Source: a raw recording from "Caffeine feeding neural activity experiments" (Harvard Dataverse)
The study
Five starved, tethered adult female Drosophila with pan-neuronal GCaMP6f and tdTomato were imaged in 4-min trials before, during and after drinking sucrose alone (one fly), or sucrose with 8 mg/ml (one) or 40 mg/ml caffeine (three). Pre-feeding trials and the sucrose fly are controls; trials of one fly are repeated measures.

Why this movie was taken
It is a post-feeding trial of a high-caffeine fly on an air-supported ball, starting 27.1 min after the start of its feeding trial (40 mg/ml caffeine + 8 mg/ml sucrose). Top: two-photon cross-section of the cervical connective, dorsal up (inferred); axons are ellipses, paired giant fibres lie at the dorsal midline; 0.48 µm/px across. Left: GCaMP green (calcium), tdTomato magenta (anatomy), not motion-corrected. Right: motion-corrected dF/F (black 0 or less, blue 40%, red 100%, orange 200%, yellow 300%, white 400% or more); F0 from this trial's dim frames; background masked; residual motion can mimic signal, mainly at edges. Bottom: synchronised side view, head right, scale unknown. 243 frames, 0.986 s each (16 scans averaged), so fast events and steps are unresolved; moving legs and ball blur.

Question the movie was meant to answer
Does activity in the connective change during this post-feeding trial, where and when, and how does it relate to the fly's behaviour?

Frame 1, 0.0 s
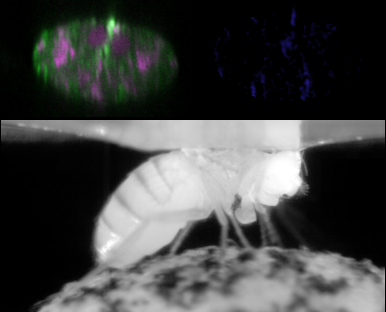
The cervical connective is the fly's neck cable: descending axons carry brain commands to the leg, wing and abdominal circuits of the ventral nerve cord, and ascending axons return reports of body state and movement. The paired giant fibres, the two large round tdTomato-filled profiles at the dorsal midline, are known from other work to drive fast escape. When axons fire, calcium enters and GCaMP6f brightens, so dF/F tracks recent spiking averaged over about a second.

The fly drank concentrated caffeine about 27 minutes ago. Caffeine can block adenosine receptors and phosphodiesterases and, at high doses, release stored calcium; which of these matters here is unknown. The trial asks whether the drug alters traffic in this cable, and whether behaviour changes with it.

At present the connective is near its baseline. Only weak, patchy dF/F appears around the midline and in a few ventral strands, and the giant fibres show no clear rise; the bright GCaMP spot beside them probably reflects high resting fluorescence more than firing. The fly stands with most legs planted and sharp, though faint smears ahead of the forelegs suggest some foreleg movement. Its abdomen is swollen and curves down to the ball, consistent with a large meal.

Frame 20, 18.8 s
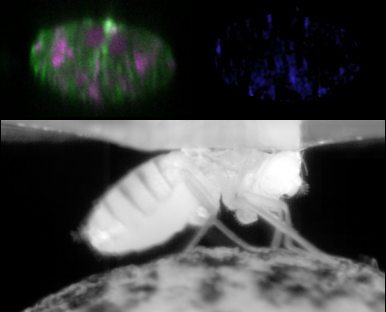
For about 16 s the fly moves its forelegs in place, then breaks into a brief bout of whole-leg stepping. Until 15.8 s the middle and hind legs stay largely planted, while fan-like smears ahead of the head show repeated foreleg sweeps, probably rubbing or grooming. At 17.8 s every leg blurs and the ball's pattern smears out almost completely, far more than in any earlier frame, so the fly probably takes several steps; their order and direction are unresolved.

The abdomen lifts and its tip protrudes at 12.9 s, settles, and lifts again with the stepping, so that by 18.8 s it is straightened clear of the ball. The earlier downward curve was therefore at least partly posture, not just the load of a meal.

The connective shows only weak dF/F: a diffuse rise near 5.9 s fades by 9.9 s although foreleg movement continues. The stepping brings only faint signal in ventral, near-midline axons, while axons on both flanks stay at baseline. In other flies, descending axons that encode walking are spread through the dorsal connective [PMC9605690], so this bout may have been too short to load them with calcium. The giant fibres show no clear rise.

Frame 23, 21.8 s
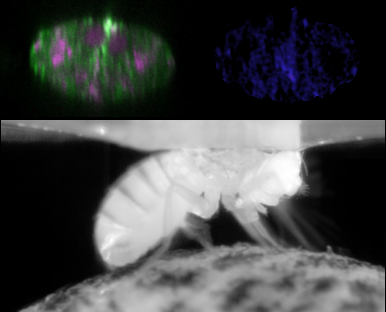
The fly curls its abdomen back down and begins using more of its legs. Most of the flexion happens between 18.8 and 19.8 s, bringing the tip back to the ball, and the curl deepens by 20.8 s and then holds. Contraction of ventral abdominal muscles, driven by motor neurons in the nerve cord, probably produces it.

Foreleg sweeps resume at 19.8 s. By 21.8 s legs farther back are also repositioned or blurred, and the ball surface slips backward beneath the fly, suggesting some forward pushing, though step order is unresolved and sustained walking isn't established.

Across the connective, dF/F changes from ventral patches to a weak, widespread rise, strongest in near-midline axons, where one small spot slightly exceeds 40%. This rise follows the start of the curl, so it may include ascending movement feedback, but GCaMP delay leaves descending commands possible. The dorsal streak lies beside the giant fibres, which still show no clear rise; residual motion may contribute there.

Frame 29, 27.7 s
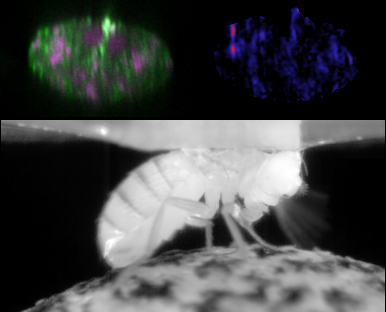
The fly stops repositioning its rear legs and returns to foreleg work from a braced stance. By 23.8 s the middle and hind legs look planted and the abdomen stays curled. One foreleg stands on the ball at 24.7-25.7 s while the other sweeps; by 26.7 s the near foreleg has lifted and sweeping ahead of the head continues, probably rubbing or grooming. A middle leg shifts backward at about the same time, but there is no sustained walking.

The widespread rise in the connective fades to weak flicker by 22.8-23.8 s although the curl holds, so it fits the movement better than the held posture. At 27.7 s a new pattern appears: axon clusters on both flanks switch on together, averaging about 20% dF/F, after being silent through the earlier sweeping and stepping. A narrow dorsolateral strand on one side is brightest, nearing 100%. GCaMP rises in both clusters while tdTomato stays level, so tissue motion is an unlikely cause. The clusters might carry a foreleg-related command or feedback, but sweeping began long before them. The giant fibres still show no clear rise.

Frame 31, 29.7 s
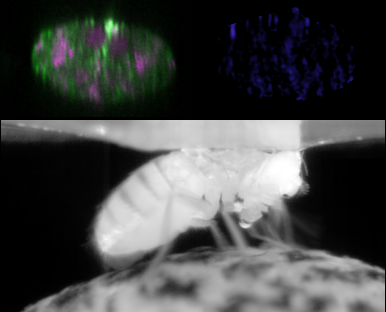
The fly breaks off its braced foreleg sweeping, puts its forelegs down and repositions several legs. At 28.7 s the forelegs blur between head and ball, the middle and hind legs lose their sharp outlines and the ball surface smears, so the legs are probably pushing on it; whether this is a step cycle can't be resolved. The abdomen stays curled through this change and begins to extend only by 29.7 s. Meanwhile a bright bead swells at the proboscis tip, probably a drop of regurgitated meal or saliva.

The connective quiets. The dorsolateral strand still nears 100% in its dorsal part at 28.7 s, then falls to near 40%. The clusters on both flanks drop from 10-16% to about 1% in the same second, and the widespread weak signal thins. The paired axons therefore switch off together, as they came on. Their silence as sweeping gives way to leg repositioning fits a foreleg-related signal, though one episode cannot show that. The giant fibres still show no clear rise.

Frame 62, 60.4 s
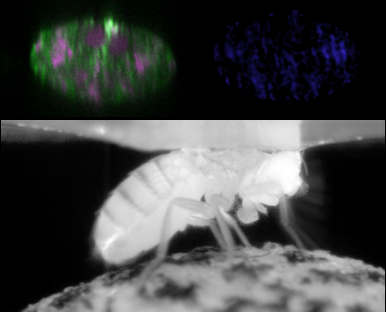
The fly returns to foreleg work from a braced stance, probably rubbing or grooming, and does not develop walking. Smears ahead of the head recur, reaching up to head level at 39.6 and 60.4 s, while the middle and hind legs support the body with small adjustments and the ball shows little net rotation. The abdomen is curled again by 34.6 s, extends with its tip protruding at 52.5-53.4 s, curls back onto the ball by 57.4 s and begins to lift once more at 60.4 s.

Connective activity comes in brief bouts. The axon clusters on both flanks come on together at 38.6-39.6, 50.5 and 58.4 s, while one rises nearly alone at 54.4 s, with a focus near 100%. Between bouts the connective is quiet (45.5, 49.5 s). Foreleg sweeping continues through several of these silences, so the axons do not simply follow it.

At 46.5-47.5 s a different pattern flashes: a small profile at one flank's edge and another on the dorsal midline beside the giant fibres both exceed 100%, then vanish by 48.5 s. These are probably surface axons. An edge spot at 50.5 s comes with a sideways shift of the connective and could be residual motion. The giant fibres show no clear rise.

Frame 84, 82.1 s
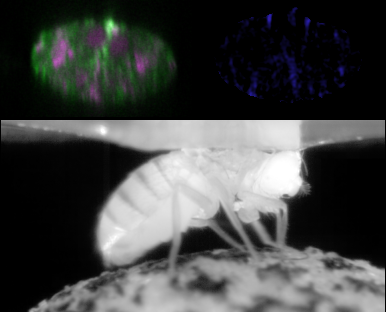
The fly alternates between braced foreleg work and short bouts of whole-leg repositioning, without sustained walking. From 61.4 to 64.3 s the legs and ball blur as the abdomen extends and then drops back. By 67.3 s the fly is braced again with its forelegs sweeping. The legs shift at 71.3-72.2 s and return to the brace. At 81.2 s all legs and the whole ball surface smear, the strongest ball movement since the stepping at 17.8 s, and by 82.1 s the fly stands sharp with the forelegs down and the hind leg drawn forward. A rock or a few steps would both fit.

The lateral axons on both flanks stay near silent during the bouts at 62-64 and 81 s. They are active from 66.3 to 74.2 s, mostly in the brace, peaking with foci above 60% at 73.2 s, then switch off by 75.2 s and stay off through sweeping at 78.2 s. Neither foreleg sweeping nor leg repositioning is therefore enough to recruit them.

At 78.2 s the surface profiles at one flank's edge and on the dorsal midline flicker again, in the same places as at 47.5 s, so they are probably axons. The opposite edge spots at 73.2 and 79.2 s could be residual motion. By 82.1 s only sparse strands remain, and the giant fibres show no clear rise.

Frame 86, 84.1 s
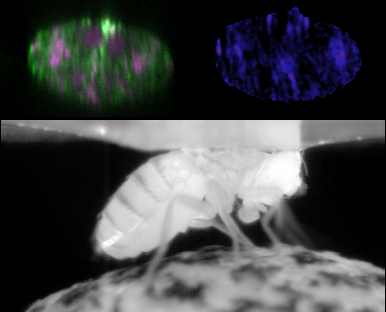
The fly pushes back out of its drawn-up stance and returns to foreleg work, and connective activity rises broadly with the change. At 83.1 s the hind leg, forelegs and ball all blur. By 84.1 s the hind foot and the ball's surface have shifted together toward the abdomen, so the planted leg probably rocked the ball back in a single push, with no step sequence visible. One foreleg now braces while the other sweeps ahead of the head, and the abdomen straightens, lifting its tip off the ball.

Axons near the midline and on both flanks begin brightening in the same frame as the movement. They strengthen at 84.1 s, with small foci above 40%, while the rear legs have settled. That timing fits feedback from repositioning as seen through slow GCaMP, but descending commands or the new foreleg sweeping could contribute. The connective has also shifted, so the hot spot at its lateral edge may be motion. The giant fibres show no clear rise.

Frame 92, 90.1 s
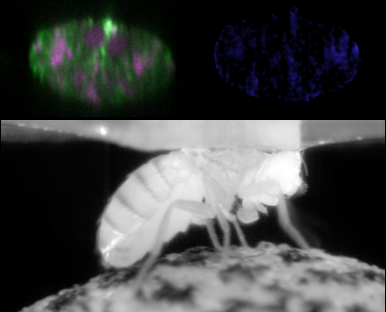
The fly settles back into a braced stance and resumes foreleg sweeping, while activity in the connective narrows from a broad rise to one lateral axon cluster. The broad signal fades at 85.1 s and is nearly gone by 86.1 s, with the rear legs planted. This fits a brief response to the push better than a signal for the stance itself.

The abdomen flexes back toward the ball between 85.1 and 86.1 s and stays lowered. The cluster, still weakly active, then strengthens at 87.1 s, with strands above 40% as one foreleg sweeps up to head level. It declines through 88.1-89.1 s as the sweeps become lower. These axons might carry foreleg commands or feedback, or delayed abdominal feedback; a shift of the connective at 87.1 s could exaggerate the peak.

By 90.1 s a foreleg stands farther ahead, the middle and hind feet are repositioned and the ball has rocked slightly toward the abdomen. This adjustment brings no broad rise, so feedback from repositioning is not uniformly strong. The giant fibres show no clear rise.

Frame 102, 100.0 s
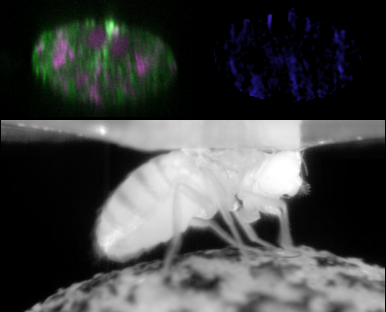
The fly makes one more high foreleg sweep, settles, then repositions its whole body, and the connective responds more strongly to the first event than the second. At 92.0 s, as a foreleg sweeps up toward head level and the abdominal tip lifts slightly, axon clusters on both flanks brighten together, with foci well above 40%. By 93.0 s the foreleg is lower and the clusters have mostly faded; by 95.0 s, with the stance held, the connective is quiet. As at 87.1 s, lateral activity accompanies a high sweep more than low ones, so these axons might carry commands or feedback for large foreleg movements, although the abdominal lift is an alternative.

A weak, diffuse rise at 97.0 s, during low sweeping, precedes visible repositioning. At 98.0 s the legs and ball blur and the abdomen begins to lift, yet only a dorsolateral patch on one flank stands out weakly. By 100.0 s the hind leg is drawn forward, the forelegs are down and the abdomen is extended off the ball. Thin lateral and ventral strands remain, but the connective has shifted, so motion may contribute. The giant fibres show no clear rise.

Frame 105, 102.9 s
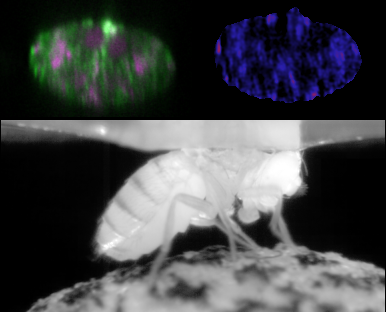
The fly pushes back out of its drawn-up stance, and a broad rise in connective activity follows, much like the one at 83-84 s. At 100.9 s the hind leg and ball blur while a foreleg sweeps low ahead of the body. By 101.9 s the hind foot and ball surface have shifted together toward the abdomen, so the planted leg probably rocked the ball in one push. The abdomen stays raised and straightens slightly more; by 102.9 s even the forelegs stand fairly sharp.

Axons near the midline and on both flanks brighten weakly during the push, then strengthen through 102.9 s, with small foci above 40%. Because activity keeps growing as the legs settle, brief movement feedback seems insufficient. Sustained posture feedback or descending commands might contribute. The connective shifts at 101.9 s, so motion could inflate the rise, especially the persistent lateral-edge spot near 100%. The giant fibres show no clear rise.

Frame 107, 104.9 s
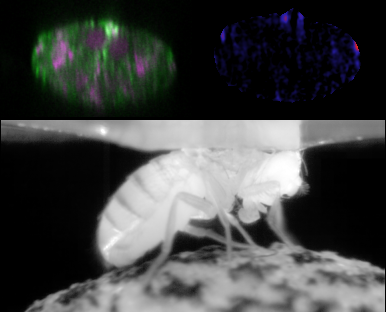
The broad activity in the connective switches off before the fly visibly leaves its stance. At 103.9 s the abdomen is still raised and the rear legs are almost unchanged, yet most near-midline and lateral axons have dimmed. A cluster on one flank stays weakly active, with a focus above 40%, and fades by 104.9 s. This weakens the earlier suggestion of sustained posture feedback. A brief descending command, or feedback from the push prolonged by GCaMP decay, fits better, although a shift of the connective may have enlarged the earlier rise.

Between 103.9 and 104.9 s the abdomen flexes down to the ball, a far-side leg is repositioned beneath the body, and the ball rocks slightly toward the abdomen. A foreleg remains blurred. No broad rise accompanies this, so the flexion may need only a few descending axons or local nerve-cord circuits; a delayed response remains possible. Instead, at 104.9 s the surface profile at one flank's edge nears 100%, with weaker signal on the dorsal midline and the other edge. This is the set seen at 47.5 and 78.2 s, so a small group of axons is probably firing there. The giant fibres show no clear rise.

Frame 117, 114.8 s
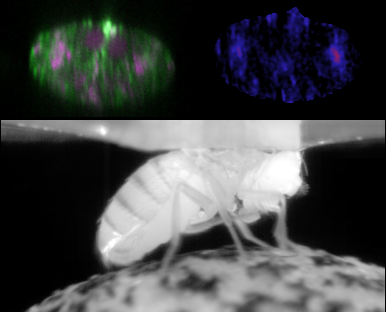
The fly makes its last high foreleg sweeps of this bout and then shifts its stance, while two different axon groups take turns. At 107.9 s a foreleg reaches well ahead of the body, the abdominal tip lifts slightly and a far-side leg blurs beneath the body. The lateral clusters on both flanks brighten together to about 24% and are quiet by 109.9 s.

As the sweeping stops, the surface profiles take over. One flank's edge brightens from 108.9 s, and at 110.8 s the opposite edge and the dorsal midline beside the giant fibres join it, the dorsal one just above 100%, with the interior almost black. They fade by 112.8 s. Compact spots brightening at opposite edges at once, while the tdTomato landmarks hold still, fit calcium entry into a few surface axons better than tissue motion.

By 112.8 s the ball has begun rocking toward the head while the interior remains quiet. By 114.8 s the hind and middle feet have moved with it, near-midline axons are weakly active, and the lateral clusters are stronger, one with a focus near 70%. This order fits delayed movement feedback, but descending commands remain possible. The giant fibres show no clear rise.

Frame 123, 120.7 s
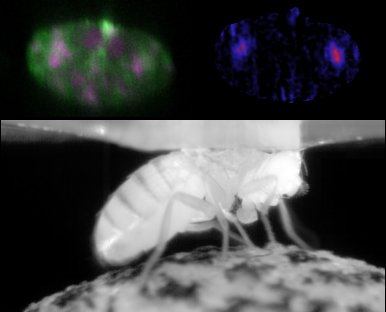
The lateral axon clusters on both flanks switch off, then return as a sustained, more selective signal while the fly goes back to foreleg work. They fade by 115.8 s and the connective is nearly silent at 116.8 s, although the abdomen is lifting with its tip protruding and a far-side leg is moving. Abdominal lifting therefore doesn't reliably recruit these axons, which weakens the abdominal explanation offered at 92 s.

As the abdomen lowers and the legs shift at 117.8 s, one flank's cluster rises first. The other strengthens later, until both have foci well above 40% at 120.7 s, while near-midline axons stay weak. A foreleg sweeps well ahead at 118.8 s, and the planted hind foot and ball drift gradually toward the abdomen. The lateral axons might carry foreleg commands or feedback from this slow push, with quiet sweeping earlier arguing against a simple foreleg code. The connective blurs at 120.7 s, but the clusters were already active. The giant fibres show no clear rise.

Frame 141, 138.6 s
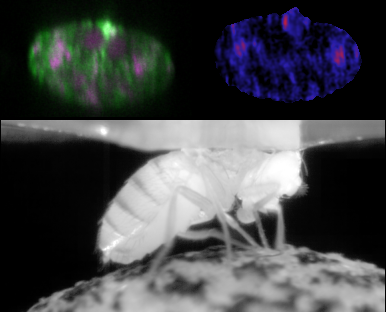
A small set of axons at the connective's surface now switches on strongly, while the fly drops its forward foreleg reach for a drawn-in stance. At 121.7 s the dorsal-midline profile beside the giant fibres and both flank edges brighten together; a ventral-midline profile joins at 122.7 s. The dorsal one climbs to about 300% at 127.7 s, fades by 131.6 s, then returns near 200% at 134.6 s. Several spots around the rim brighten at once in GCaMP while tdTomato landmarks stay put, and they persist at 129.6 s when the interior is nearly silent. They are therefore probably active axons rather than residual motion, although dim edges inflate their percentages.

The lateral clusters follow a different schedule. They peak together at 125.7 s (one stronger), at 133.6 s within a broad rise, and at 138.6 s, when weak dF/F fills much of the ventral and central connective. From 132.6 s the forelegs are drawn back and the hind leg is repositioned, and at 135.6 s the hind and far-side legs blur. The broad rises bracket these movements, so delayed leg feedback could contribute but cannot be separated from commands. A wide forward sweep isn't required. The giant fibres stay dark within the broad rise.

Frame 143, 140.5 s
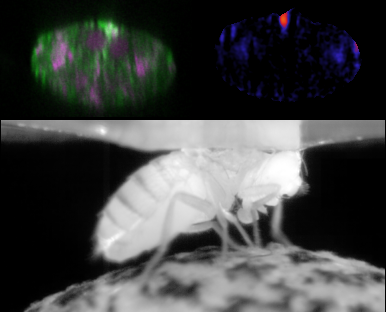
The connective's broad activity collapses within about two seconds, just as the fly shifts its stance again. The central and ventral rise thins first at 139.5 s, while the lateral clusters last longer and unequally: one keeps foci near 100% as the other weakens. By 140.5 s only a faint haze remains on both flanks. This fits axons that have stopped or slowed firing as their calcium clears, with the lateral groups switching off last.

The abdomen blurs slightly at 139.5 s and is higher and straighter by 140.5 s. A foreleg foot now stands farther ahead, and the planted hind foot and ball have shifted together toward the abdomen. Unlike the pushes near 83 and 101 s, this adjustment comes with falling activity, so backward rocking doesn't by itself recruit a broad rise; a delayed response remains possible.

The surface axons run against this trend. At 139.5 s the dorsal-midline profile and one flank's edge flash to about 200% while the centre dims; by 140.5 s the edge has lost most of its signal and the dorsal one still exceeds 100%. Their independent timing argues against one shared cause such as a focus change. The giant fibres show no clear rise.

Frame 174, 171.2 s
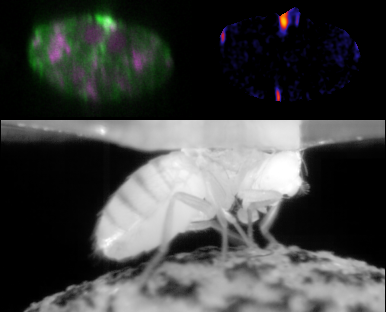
The fly settles into its longest spell of quiet standing so far, and the surface axons now fire in separate slow bouts. The middle and hind feet hold nearly the same places and the ball shows little net rotation. The forward foreleg is drawn back by 145.5 s, blurs at 161.3 s and then stands bent and sharp.

The dorsal-midline profile beside the giant fibres rises with both flank edges at 148.5-150.4, 159.3-164.3 and 168.2-171.2 s, peaking near 270, 290 and 330%. Each bout starts within a second or two and decays over several, as calcium would; the ventral-midline profile joins only from 166.3 s. In other flies, descending axons that encode resting lie close to the giant fibres and at the connective's lateral extremes [PMC9605690]. These might be such axons, coming on as the fly stops moving, but their identity is unknown.

The lateral clusters keep their own rhythm. They peak together at 151.4 and 165.3 s with foci above 50% and more weakly at 161.3 s, falling silent at 153.4 and 156.4 s. Only the weak 161.3 s bout has a clear foreleg counterpart, so they might carry small postural corrections or descending signals with little visible output. The giant fibres show no clear rise.

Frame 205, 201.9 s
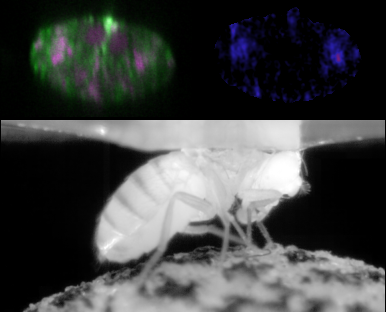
The fly keeps standing quietly, yet its lateral axons produce one of their longest bouts. From 178.1 to 180.1 s a weak rise spreads across the connective, and the clusters on both flanks then stay active to 185.1 s, peaking at 182.1 s with foci near 90%. The feet and ball barely move during most of this; the forelegs visibly rearrange only at about 184.1 s. Feedback from a large movement therefore cannot explain the bout; a descending or tonic postural signal might.

The clusters fade by 186.1 s and are silent at 196.9 s. Far-side leg movements at 173.2 and 192.0 s bring almost no lateral signal, so these axons don't report every leg adjustment equally. They return as a bilateral pair at 199.9-201.9 s, with a focus above 40%, while central axons stay near baseline.

The surface axons alternate rather than join in. They are nearly dark at the lateral peak, reach about 300% on the dorsal midline at 191.0 s with both flank edges, and flicker near 110-120% at 196.9 and 199.9 s before going dark. The two groups are probably driven independently. The giant fibres show no clear rise, and nothing here suggests walking or escape.

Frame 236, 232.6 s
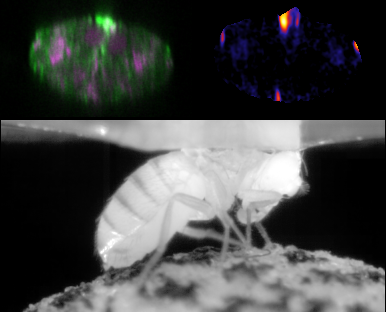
The fly stays in its quiet stance while its surface axons become the most active part of the connective. The near hind foot and ball barely move and the forelegs hold their posture. The dorsal-midline profile beside the giant fibres rises with both flank edges at 206.8-210.8 s, again at 213.8 and 219.7-220.7 s, and then stays on from 223.7 to 232.6 s, exceeding 350%. The ventral-midline profile joins this last bout from 224.7 s. The spots brighten in GCaMP while tdTomato landmarks hold their places, so firing is a better explanation than residual motion. Their persistence in stillness fits a resting or tonic-posture signal, but a neuromodulatory role is equally possible.

The lateral clusters fall to low, intermittent activity. The pair seen at 201.9 s weakens by 203.9 s and returns only in brief, mostly weak flickers up to 232.6 s, with no consistent tie to the dips of the abdominal tip. A far-side leg drops toward the ball at 227.6 s while the interior stays silent, again showing that not every leg adjustment recruits these axons. The giant fibres show no clear rise.

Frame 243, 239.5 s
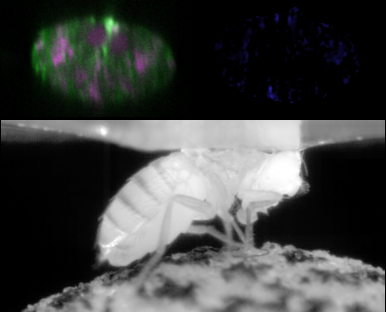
The fly gathers several legs beneath its thorax and lifts its abdominal tip slightly, and the connective's activity mostly falls outside that movement. At 233.6 s weak dF/F spreads across near-midline, lateral and ventral axons while the posture holds; it thins by 234.6 s. A far-side leg and the abdominal tip blur at 235.5 s with the interior nearly silent, and by 237.5 s the forward foot is drawn back. The near hind foot and ball barely move.

This rise precedes visible repositioning, so feedback from that movement cannot explain it. A descending preparatory signal is possible, as are unseen muscle tension or connective motion. Both flanks brighten weakly at 238.5 s, more on one side, after the legs settle, then fade by 239.5 s, which could be delayed feedback.

The surface axons shut down across the same seconds. The dorsal-midline profile falls from about 290% at 233.6 s to 190, 100 and 50% over the next three, a smooth decline that looks like calcium clearing after firing stops. Their long bout therefore ends just before and during the leg movement, as a rest-related signal would. The giant fibres show no clear rise. The trial ends in quiet standing with intermittent activity; alone, it cannot attribute either to caffeine.

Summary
The cervical connective carries descending commands from the brain to the nerve cord and ascending reports back, and GCaMP6f brightens in its axons as firing brings in calcium. About 27 minutes after its caffeine meal began, the fly moved mostly in place. It swept its forelegs from a braced stance until about 110 s, probably rubbing or grooming, with short bouts of stepping or pushing (17.8, 61-64, 81.2, 98-101 s). It then quietened, and after about 140 s it mostly stood still.

Three kinds of activity came and went. Weak broad rises (84.1, 102.9, 133.6, 138.6, 179-180, 233.6 s) lasted a few seconds. Lateral clusters on both flanks, silent until 27.7 s, switched on together in bouts a few seconds long, strongest between 110 and 185 s. A few surface axons, on the dorsal midline beside the giant fibres, at both flank edges and at the ventral midline, flickered at 47.5, 78.2 and 104.9 s, then fired in long bouts from 110.8 s, reaching about 300% and more. The giant fibres never clearly rose.

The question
Yes, activity changes, and its place shifts. Surface axons grow from almost nothing to the strongest signal as foreleg sweeping gives way to standing (127.7, 149.4, 169.2, 191.0, 232.6 s), then fade as the legs move at 234-236 s. Lateral bouts rise and later wane. Behavioural links differ by group: central axons follow leg movement modestly (correlation about 0.4), while lateral clusters do not (about 0.1) and stayed silent during the stepping at 17.8 s. In an unfed trial of another fly, by contrast, the connective averaged 22% dF/F during ball-turning bouts and 6% when still; here it averaged about 5% in both, though this fly hardly walked. Slow imaging cannot separate commands from feedback, and no spreading wave was resolved. Without this fly's own pre-feeding trial, nothing here can be attributed to caffeine; unfed flies also show bright edge axons, there mainly during movement.

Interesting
1. Surface axons fire in slow bouts during stillness. Their positions match rest-encoding descending axons reported beside the giant fibres and at the lateral extremes [PMC9605690], but neuromodulatory axons are possible. I am fairly confident the signal is real, because compact spots brighten in GCaMP with tdTomato landmarks aligned, and not confident of identity. Image sparse driver lines for such axons before and after sugar or caffeine meals.

2. The lateral clusters are tightly paired (left-right correlation about 0.87) without a consistent movement. They might carry a shared postural or arousal signal; in other work many ascending neurons encode behavioural state rather than joint angles [PMC10076225]. Confidence is high for the pairing and low for its meaning. Image candidate lines with faster scanning and leg tracking.

3. Similar pushes recruit the connective differently: broadly near 84 and 102.9 s, but not at 81.2, 90.1 or 140.5 s. State-dependent gating of leg feedback could explain this, as could different muscle forces. Confidence is low. Impose identical leg movements during quiet and active states, with and without silencing leg proprioceptors.

